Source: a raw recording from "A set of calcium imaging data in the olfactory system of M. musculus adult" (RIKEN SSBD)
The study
In vivo two-photon calcium imaging at several levels of the adult mouse olfactory system (sensory neuron cell bodies, their axon terminals in glomeruli, mitral/tufted cells), comparing activity during nasal airflow and during odors at several dilutions.

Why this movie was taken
It is one trial from an odor series, here citral 1:100 (dilution inferred from the file name), in a living, tracheotomized mouse with artificial sniffing, one cycle per 0.6 s (inferred). GCaMP3 (brighter when calcium rises) is in mitral/tufted cells, inferred to be their dendrites in glomeruli. Both panels show the same 509 x 509 µm field. Left: fluorescence in gray, lightly smoothed. Right: dF/F against the mean of 48-53 s, blurred by 4 µm: black no change, red +30%, yellow +80%, white +150% or more, blue -25%, cyan -50%. There are 88 frames, 0.429 s apart (3-frame running mean), covering 39.9-77.3 s of an 81 s recording. Odor times are not recorded; onset near 55 s is inferred from sampled trials of the series. No motion or bleaching correction; detector offset not subtracted. Single sniffs cannot be resolved, and fast flicker or banding may be aliasing.

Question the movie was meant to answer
Does mitral/tufted cell fluorescence change around the presumed citral delivery, and if so where, in which direction and for how long?

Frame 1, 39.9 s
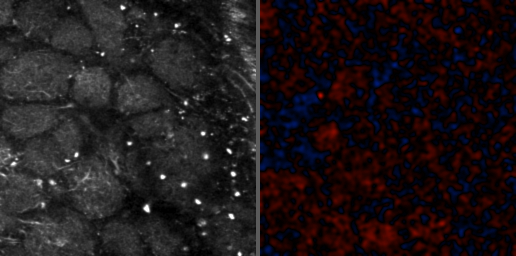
We are looking into the glomerular layer of a living mouse's olfactory bulb, where the rounded fields in the gray image are glomeruli filled with the GCaMP3-labelled apical dendrites of mitral and tufted cells. Some fine processes cross or run between them, and the dark seams are probably unlabelled periglomerular cells and vessels. From other work, each glomerulus collects the axons of sensory neurons expressing one odorant receptor. Their glutamate release depolarizes the tufts and calcium enters, while local interneurons inhibit both the axon terminals and the dendrites. An odor can therefore raise or lower calcium, glomerulus by glomerulus. Artificial sniffing moves air through the nose rhythmically, and in other mice sensory neurons and mitral/tufted cells both lock to sniffs (PMC7378796), so the resting state need not be silent.

The experiment asks which of these tufts citral will excite or suppress. At this point, well before the presumed delivery, the network is at baseline: most of the field shows only weak, mottled deviations from the reference. A compact round glomerulus and a smaller one below it sit slightly above reference, as do several glomeruli at the lower edge, all by less than +10%, while tissue beside the first two sits slightly below. Because these patches follow glomerular outlines, they may reflect spontaneous or airflow-driven activity, though slow drift could contribute. The very bright puncta are probably autofluorescent deposits or strongly labelled structures; brightness alone does not indicate activity.

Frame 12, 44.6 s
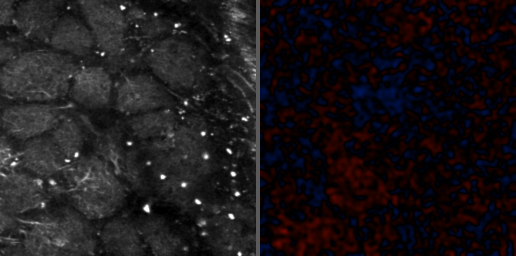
The network is still at baseline, and its tufts fluctuate weakly, glomerulus by glomerulus, rather than responding together. The two glomeruli that sat above reference have lost that elevation; most of it was gone within about two seconds, which argues against slow drift as its cause. The large glomerulus with bright branching dendrites dips below reference, recovers, dips again and is now slightly above it. The glomerulus beside the compact round one has stayed a few percent below reference since about 40.3 s.

Because these patches roughly follow glomerular borders, they probably reflect shared input to sister mitral/tufted dendrites: airflow-driven or spontaneous sensory input, shaped by local inhibition. Sniff-locked calcium sampled too slowly could also appear as this waxing and waning, and slight tissue movement is not excluded. The glomeruli hold their positions in the gray image. A citral response will have to be larger or longer-lasting than these fluctuations.

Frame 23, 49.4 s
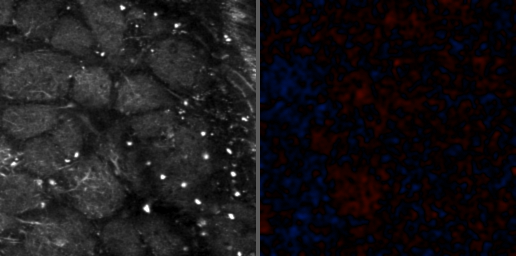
The tufts are still in baseline activity, with neighbouring glomeruli fluctuating independently and no shared response. The large glomerulus with bright branching dendrites switches from slightly above reference to below it within about a second. It stays mostly low or near reference until 48.5 s, then is slightly above again at 49.4 s. While it first dips, the glomerulus below it is still elevated, and that elevation fades by about 47 s. Opposite signs in neighbours argue against a field-wide brightness change and fit separate sensory inputs, with local inhibition possibly contributing. Aliased sniff-locked calcium remains possible, as does slight local movement.

The glomerulus beside the compact round one returns close to reference by about 45.5 s, dips briefly again at 48.1 s and is back near reference at 48.5 s, so its long dip was temporary. The big glomerulus on the other side of the round one goes from slightly high at 48.1 s to slightly low. Since 48 s these frames belong to the reference period, which by itself favours small deviations. This restlessness is the background against which citral must be judged.

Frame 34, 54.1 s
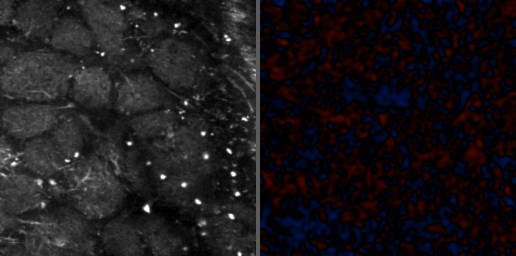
The mitral/tufted tufts are still in baseline activity, and no citral response is visible by 54.1 s, just before the presumed onset. The glomerulus with bright branching dendrites drops from slightly above reference to below it within about a second, is clearly elevated again at 52.4 s, and is back near reference by 53.2 s. At 51.1 s the big glomerulus rises slightly while the compact round one and the glomerulus beside it dip. The round one dips again to about -6% at 52.8 s, its largest baseline change, and partly recovers within a second. Its neighbour is elevated at 53.2 s and low again at 54.1 s.

These reversals support separate, fluctuating drive to each glomerulus, probably airflow-evoked or spontaneous input shaped by local inhibition. Calcium entering with each sniff, sampled too slowly, could also produce them. None lasts or spreads, so neither the brief rise at 53.2 s nor the dip that follows it counts as early excitation or suppression by odor. The weak positive mottling since 53 s is also too patchy to be a response.

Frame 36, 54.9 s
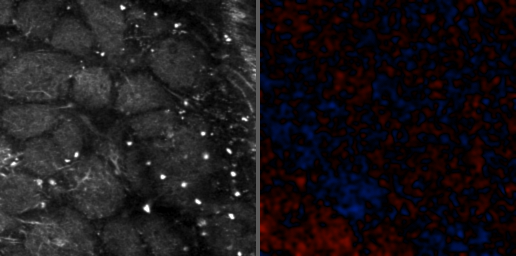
Neighbouring tufts now diverge in sign more strongly than a second ago, right at the presumed citral onset. The glomerulus below the one with bright branching dendrites goes from slightly below reference at 54.1 s to near it at 54.5 s and clearly above it at 54.9 s, still well under +30%. Over the same second the branching glomerulus falls below reference, and the glomeruli above it dip more weakly. The dip beside the compact round glomerulus has mostly faded.

The rise could be the first sensory drive reaching one set of sister dendrites, with interneurons probably suppressing its neighbours. However, this same pair took opposite signs during baseline, so airflow-driven or spontaneous input, or aliased sniff-locked calcium, explains it equally well so far. The running mean also blurs onset by about half a second. Only persistence or growth would mark it as a citral response; most of the field remains at baseline.

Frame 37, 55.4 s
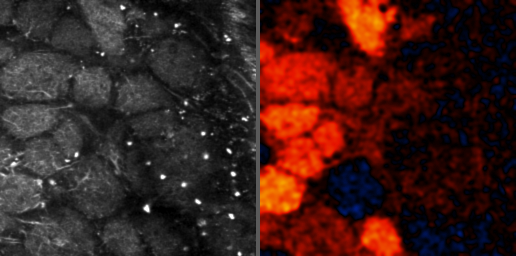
Citral has probably reached the sensory neurons: within one frame, mitral/tufted tufts in many glomeruli gain calcium together, well beyond any baseline fluctuation. The elongated glomerulus at the field's edge and the one bordering the branching glomerulus reach roughly +50%. The flattened glomerulus under the big one, its two smaller neighbours and a small one diagonally below the branching glomerulus follow closely, at about +30-40%; the big and compact round glomeruli rise less. The increases stop at glomerular borders, as expected if glutamate from each glomerulus's receptor-matched axons drives its sister dendrites, and unlike a field-wide brightness shift. The running mean probably understates this first rise.

The branching glomerulus stays slightly below reference amid these rises. Lateral inhibition could hold it there, but it was already low and dipped similarly during baseline. The glomerulus below it, the early riser at 54.9 s, now reaches about +13%, beyond its baseline range, so it is joining the response weakly; its earlier rise alone was still baseline-sized. Glomeruli on the far side remain near baseline.

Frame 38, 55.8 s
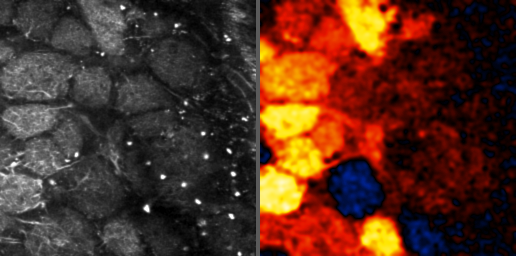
The excited tufts are gaining more calcium, while a few neighbours are losing it, so the presumed citral response now has two signs. The edge glomeruli, the flattened one, its smaller neighbour nearer the edge and the small one diagonally below the branching glomerulus now reach about +70-100%; the big one trails. Continued sensory glutamate release probably outpaces calcium clearance, although frame averaging stretches this rise. Glomeruli above the big one join late, perhaps through weaker or slower drive. Processes beside the branching glomerulus also brighten, probably dendrites belonging to active tufts.

The branching glomerulus becomes more evenly reduced, to about -9%, roughly twice its deepest baseline dip, and another dips to about -7% beyond the small active one. Lateral inhibition by interneurons, or loss of airflow-driven input, could explain this. The compact round glomerulus stops gaining at about +17% while its excited neighbours climb, perhaps by the same means. The glomerulus below the branching one keeps growing, to about +28%, but remains among the weaker responders.

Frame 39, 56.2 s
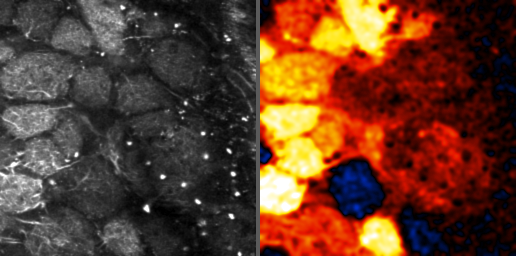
Citral-evoked drive is still building and recruiting more tufts, so mitral/tufted calcium now rises in two groups, one early and strong, one late and weaker. The glomerulus bordering the branching one approaches +150%, and the flattened glomerulus, its neighbour nearer the edge and the small one diagonally below also climb, so calcium entry still exceeds clearance. Above the big glomerulus, the one beside the elongated edge glomerulus roughly doubles its gain, to about +80%.

Across the field, the broad, dim glomerular region beyond the branching glomerulus rises to about +20-30%. Its sensory neurons probably respond weakly, although spillover from out-of-focus tufts could contribute. The bright puncta inside it stay flat, appearing as holes in the response, which supports autofluorescent deposits rather than active cells.

The branching glomerulus and the one beyond the small active glomerulus remain reduced but scarcely deepen while their neighbours gain. Suppression there has therefore probably levelled off early, whether from lateral inhibition or lost airflow drive.

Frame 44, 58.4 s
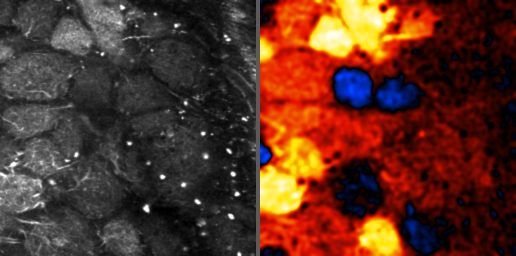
Suppression spreads to two more glomeruli, later than in the first pair. The compact round glomerulus and its neighbour flip from slightly above reference to clearly below it by 56.7 s, deepen until about 57.5-58 s, then hold at roughly -20% and -12%. A glomerulus cut off by the field edge near the flattened one sinks more gradually, also to about -20%, without a clear rise first. For calcium to fall below reference, their tufts must have had ongoing activity, probably airflow-driven. The delay and brief earlier rise in the round one fit interneurons recruited by active glomeruli silencing its dendrites or axon terminals. Loss of sensory input is as plausible: in other mice, suppressed mitral/tufted calcium nearly always came with reduced glutamate input (PMC8059884).

The excited tufts separate into different time courses. The flattened glomerulus and the big one lose about half their gain or more, probably through adaptation or inhibition, whereas the glomerulus beside the elongated edge one climbs to about +145% at 57.5 s and stays high. The small one diagonally below the branching glomerulus also persists.

The branching glomerulus recovers nearly to reference, so its suppression was not a stable plateau, as I suggested.

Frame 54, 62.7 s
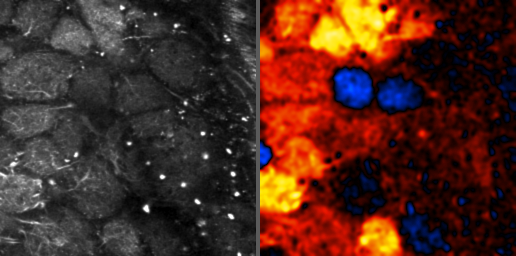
The citral response has settled into a sustained phase: excited tufts lose calcium slowly, while the strongest suppression holds. The glomerulus beside the elongated edge one, the one bordering the branching glomerulus and the small active one below it sink gradually, yet remain at about +60-90%. GCaMP3 signals normally decay within about a second or so, so continuing drive probably maintains them, weakened by receptor adaptation, presynaptic inhibition or falling odor concentration. Across the field, the broad dim region's weak gain nearly disappears, as expected if its drive was marginal, though bleaching could contribute.

The compact round glomerulus and its neighbour stay near -22% and -15% throughout, with no rebound. Their suppression does not weaken in step with the excitation, so inhibition may saturate or come from still-active inputs; persistent loss of airflow-driven input remains possible.

The branching glomerulus deepens slightly again at 60.5 s, to about -5%, then drifts back toward reference. These dips are no larger than its baseline fluctuations, so lasting suppression there is not established.

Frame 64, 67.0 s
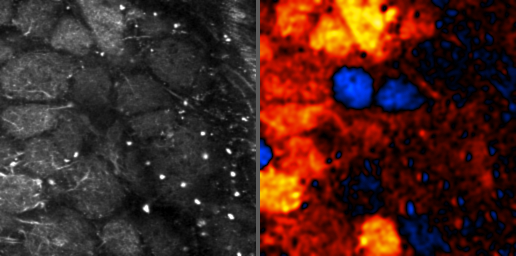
The tufts stay in the sustained phase of the citral response, about 12 s after its start, with no abrupt offset or rebound. Excited glomeruli decline at different rates: the one bordering the branching glomerulus, the small active one below it and the one beside the elongated edge glomerulus sink to roughly +50-70%, while the elongated one holds near +80% and the flattened one barely changes. Citral or a lingering residue probably still drives the sensory neurons, with adaptation or presynaptic inhibition differing between glomeruli. During this phase the excited tufts ripple by several percent with a period near 1.5 s, as expected if calcium rises with each 0.6 s sniff and is sampled too slowly.

The compact round glomerulus and its neighbour hold near -22% and -15%, and the one cut off by the field edge near -22%. Their steadiness argues against strong bleaching as the cause of the excited tufts' decline. The round one also lacks the faint ripple of about 1% it had in baseline, which fits lost or silenced airflow-driven activity.

The branching glomerulus only fluctuates within its baseline range. A far-side glomerulus slips slightly below reference, too weakly to separate suppression from slow drift.

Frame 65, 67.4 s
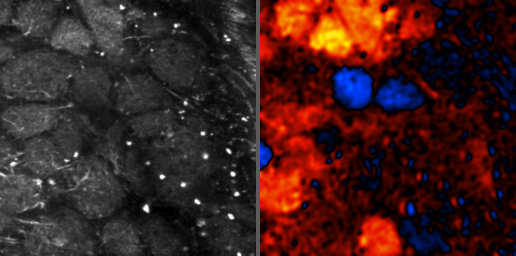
Citral's drive is probably ending: many excited tufts lose calcium together within one frame, after seconds of slow, uneven decline. The elongated edge glomerulus falls from about +75% to +50%, the one bordering the branching glomerulus and the small active one each drop to about +35%, the flattened one weakens, and the big one returns most of the way to reference. Sensory glutamate release has probably fallen sharply, so extrusion and buffering now outpace calcium entry. A burst of inhibition is possible, and one frame does not yet prove odor offset.

The fall is selective. The glomerulus beside the elongated one does not fall but edges up by about 5%, as does the one on its other side; this is still within the ripple seen during the sustained phase. Their input may outlast the others', or some restraint on them may be weakening. The compact round glomerulus and its neighbour stay near -23% and -15%, which argues against a field-wide dimming. Their suppression also began over a second after excitation, so interneuron-mediated inhibition could lag at offset too.

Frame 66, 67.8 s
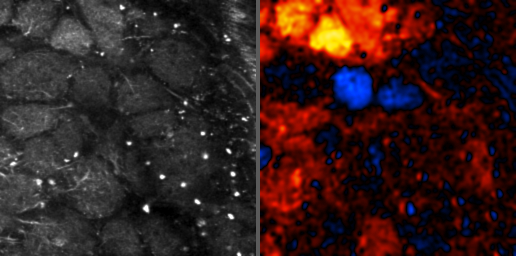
Most citral-excited tufts keep losing calcium for a second frame, so the drop at 67.4 s was no one-frame dip, and the odor-driven input has probably ended or fallen sharply. The glomerulus bordering the branching one roughly halves again, to about +17%, as does the small active one, while the big one is now at reference. This fast fall, stretched somewhat by the running mean, fits calcium being cleared after sensory glutamate release drops. The flattened glomerulus falls less.

The glomerulus beside the elongated edge one moves the opposite way: it gains calcium, from about +74% to +85%, and the one on its other side rises from +47% to +56%. Slow loss of residual citral would not raise calcium, so their tufts are probably receiving extra drive, or losing inhibition or sensory-neuron saturation, as citral falls.

Suppression begins to ease unevenly: the compact round glomerulus stays low and its neighbour moves only slightly, but the one cut off by the field edge recovers from about -22% to -12%. Inhibition may be starting to lift there, though one frame is weak evidence.

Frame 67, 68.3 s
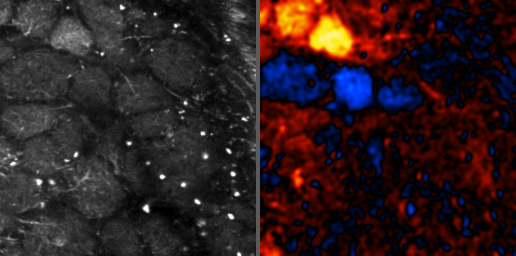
While most excited tufts fall silent, the glomerulus beside the elongated edge one gains calcium for a third frame, reaching about +98% from +69% at 67.0 s. The one on its other side reaches about +59%. This is an off-response, probably because falling citral frees their sensory neurons from saturation or their dendrites from inhibition; in other mice a subset of mitral/tufted cells responds to drops in odor concentration (PMC6397952). Most others keep clearing calcium: the elongated edge glomerulus falls to roughly +13%, and the small active one and the one bordering the branching glomerulus are near reference.

The big glomerulus swings from excitation into suppression: its tufts, at reference at 67.8 s, drop to about -10% across their whole extent. Losing citral's drive alone would return them only to their airflow-driven baseline, so something probably suppresses that ongoing activity. Inhibition previously masked by excitation, or sensory axons depressed after prolonged firing, could do this; the dip is more than twice any in its baseline.

The compact round glomerulus remains deeply suppressed and its neighbour recovers little, while the one cut off by the field edge continues toward reference.

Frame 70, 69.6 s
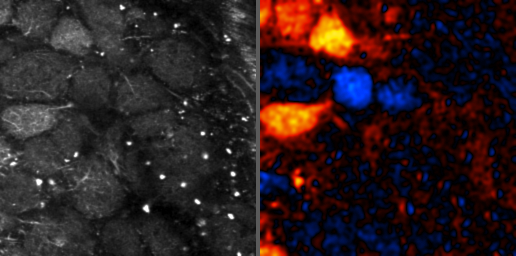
The flattened glomerulus now re-excites about a second after most other tufts began to quieten: its gain, down to about +14% at 68.3 s, climbs steeply through 69.1 s, then slows at about +58%. Nothing in baseline approached this. A glomerulus cut off by the field corner climbs too, from about +25% to +48%, although it stayed near reference throughout the main citral response. These are probably off-responses: falling odor may relieve their dendrites or sensory axons of inhibition, or bring sensory neurons out of a saturated, depressed state. A second odor arrival is unlikely, since most other citral-excited glomeruli do not rise. A tapering extension of the flattened glomerulus and a short process beyond it brighten too, probably dendrites carrying the same calcium rise.

The big glomerulus next to it eases only slightly toward reference, and part of the one bordering the branching glomerulus now lies near -10%. The compact round glomerulus stays near -25% and its neighbour near -13%, whereas the one cut off by the edge near the flattened glomerulus recovers to slightly above reference, so suppression lifts in only some glomeruli. The glomerulus beside the elongated one falls from its +98% peak to about +77%, and the one on its other side drops to roughly +40%.

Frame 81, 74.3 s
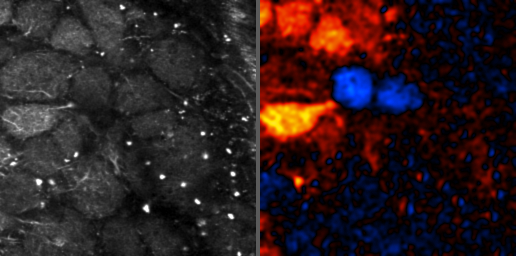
The citral after-effect persists in a few glomeruli about seven seconds after most excited tufts began to lose their drive. The flattened glomerulus climbs further, to about +75% by 71-72.6 s, then fluctuates between about +60% and +70%. GCaMP3 would have faded within this time without continuing calcium entry, so a brief rebound is less likely than sustained drive, perhaps from residual citral acting on sensory neurons released from saturation or inhibition. The corner glomerulus instead declines, from about +48% to +30% or less. Its more transient rise shows that off-responses differ between glomeruli. The big glomerulus drifts from suppression through reference to nearly +10% by 72.6 s, so its suppression lifts without a comparable surge.

The glomerulus beside the elongated one sinks from about +77% to +50%, as expected if its input is waning, while the one on its other side holds near +30-35%. The elongated one creeps back up, from about +6% to +20%.

The compact round glomerulus stays near -24%, and its neighbour deepens slightly, to about -17%; part of the glomerulus bordering the branching one stays near -10%. Suppression therefore outlasts most excitation. Interneurons driven by the still-active glomeruli could maintain it, although depressed airflow-driven input is equally possible.

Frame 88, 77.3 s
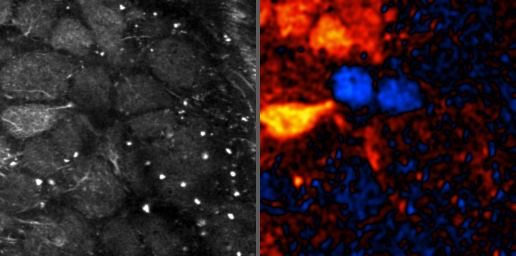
The network has not returned to baseline when the movie ends, about 10 s after most excited tufts lost their drive. The flattened glomerulus eases to about +48% by 76.4 s, then climbs back to roughly +65% by 77.3 s. Its calcium entry therefore continues, and since 70 s it has rippled with a period near 1.5 s, as expected if sniff-locked input is sampled too slowly; slower changes in residual citral could add to the swing. The glomerulus beside the elongated one stays near +50%, so its slow decline has nearly stopped, and the big one remains only slightly elevated.

The compact round glomerulus stays near -24%, now about 20 s after its suppression began, and its neighbour stays near -16 to -18%. Persistent inhibition or depressed airflow-driven input still fits.

The branching glomerulus ends slightly low, a baseline-sized change, but processes beside it brighten to about +20%, more than in baseline, so some dendrites there are gaining calcium. Citral thus probably evoked excitation, suppression and delayed re-excitation glomerulus by glomerulus. Two other citral trials of this field repeat the onset, offset and re-excitation within about a frame, which argues for a stimulus-locked sequence, although without recorded odor times or an odor-free trial the cause remains inferred.

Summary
Each glomerulus gathers sensory axons that share one receptor. Their glutamate raises calcium in mitral/tufted tufts, while interneurons can suppress axons and dendrites. From 39.9 to 54.9 s, tufts fluctuated weakly and independently, probably through airflow-driven or spontaneous input. At 55.4 s many glomeruli gained calcium together, and the strongest approached +150% by 56-58 s. The branching glomerulus dipped only briefly, to about -9%. From 56.7 s the compact round glomerulus and its neighbour fell below reference, reaching roughly -20% and -12% by 58 s. Excitation then declined slowly until 67.4 s, when many tufts lost calcium within about a second, probably as citral drive ended. The glomerulus beside the elongated edge one instead rose, from about +69% to +98% at 68.3 s. The big glomerulus passed briefly into suppression. The flattened one re-excited from 68.7 s and ended near +65%; a corner glomerulus, almost unresponsive before, rose to about +48% and then faded. At 77.3 s the round pair was still suppressed, so the network had not returned to baseline.

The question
Yes, fluorescence changes in both directions, glomerulus by glomerulus. Rises begin at 55.4 s, and most last until 67.4-68.3 s (about 12-13 s). The glomerulus beside the elongated edge one stays elevated to the end, near +50%. The round pair is suppressed for at least 20 s, from 56.7 s to the end. The 54.9, 58.4, 67.8 and 77.3 s frames show baseline, response, decline and after-effect. The movie answers clearly that, where and in which direction fluorescence changes, but only partly for how long: some responses outlast the recording. Two other citral trials of the same field repeat the onset, offset and re-excitation within about a frame, but odor times and an odor-free trial are missing, so attribution to citral is inferred. The unsubtracted offset makes percentages approximate, probably too small; drift could affect weak late changes.

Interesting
1. Suppression of the round glomerulus starts over a second after excitation, outlasts most of it and repeats in both other trials; its neighbour varies, and in one trial was first strongly excited. Recruited interneurons could maintain it, or airflow-driven sensory input could stay depressed. Loss of the round one's faint sniff-related ripple fits either. In other mice, suppressed mitral/tufted calcium nearly always came with reduced glutamate input (PMC8059884). The timing is clear; the mechanism is uncertain. Imaging sensory terminals in the same glomeruli, then locally blocking GABA receptors, would separate these.

2. The flattened glomerulus responds twice: first with the others, then from 68.7 s as they quiet. The corner glomerulus responds almost only then. Falling citral may release them from inhibition or sensory-neuron saturation. I am confident of these late rises, which all three trials share, not of their cause. Repeated trials with measured odor concentration, several dilutions and terminal imaging would test it.

3. The glomerulus beside the elongated edge one gains calcium at the apparent offset, then declines slowly. Some mitral/tufted cells respond to drops in concentration (PMC6397952); release from inhibition or receptor saturation could do this, and residual citral could sustain the tail. The rise is clear and repeats in both other trials; its cause is a guess. Comparing dilutions, flushing the nasal cavity quickly and imaging terminals would help.

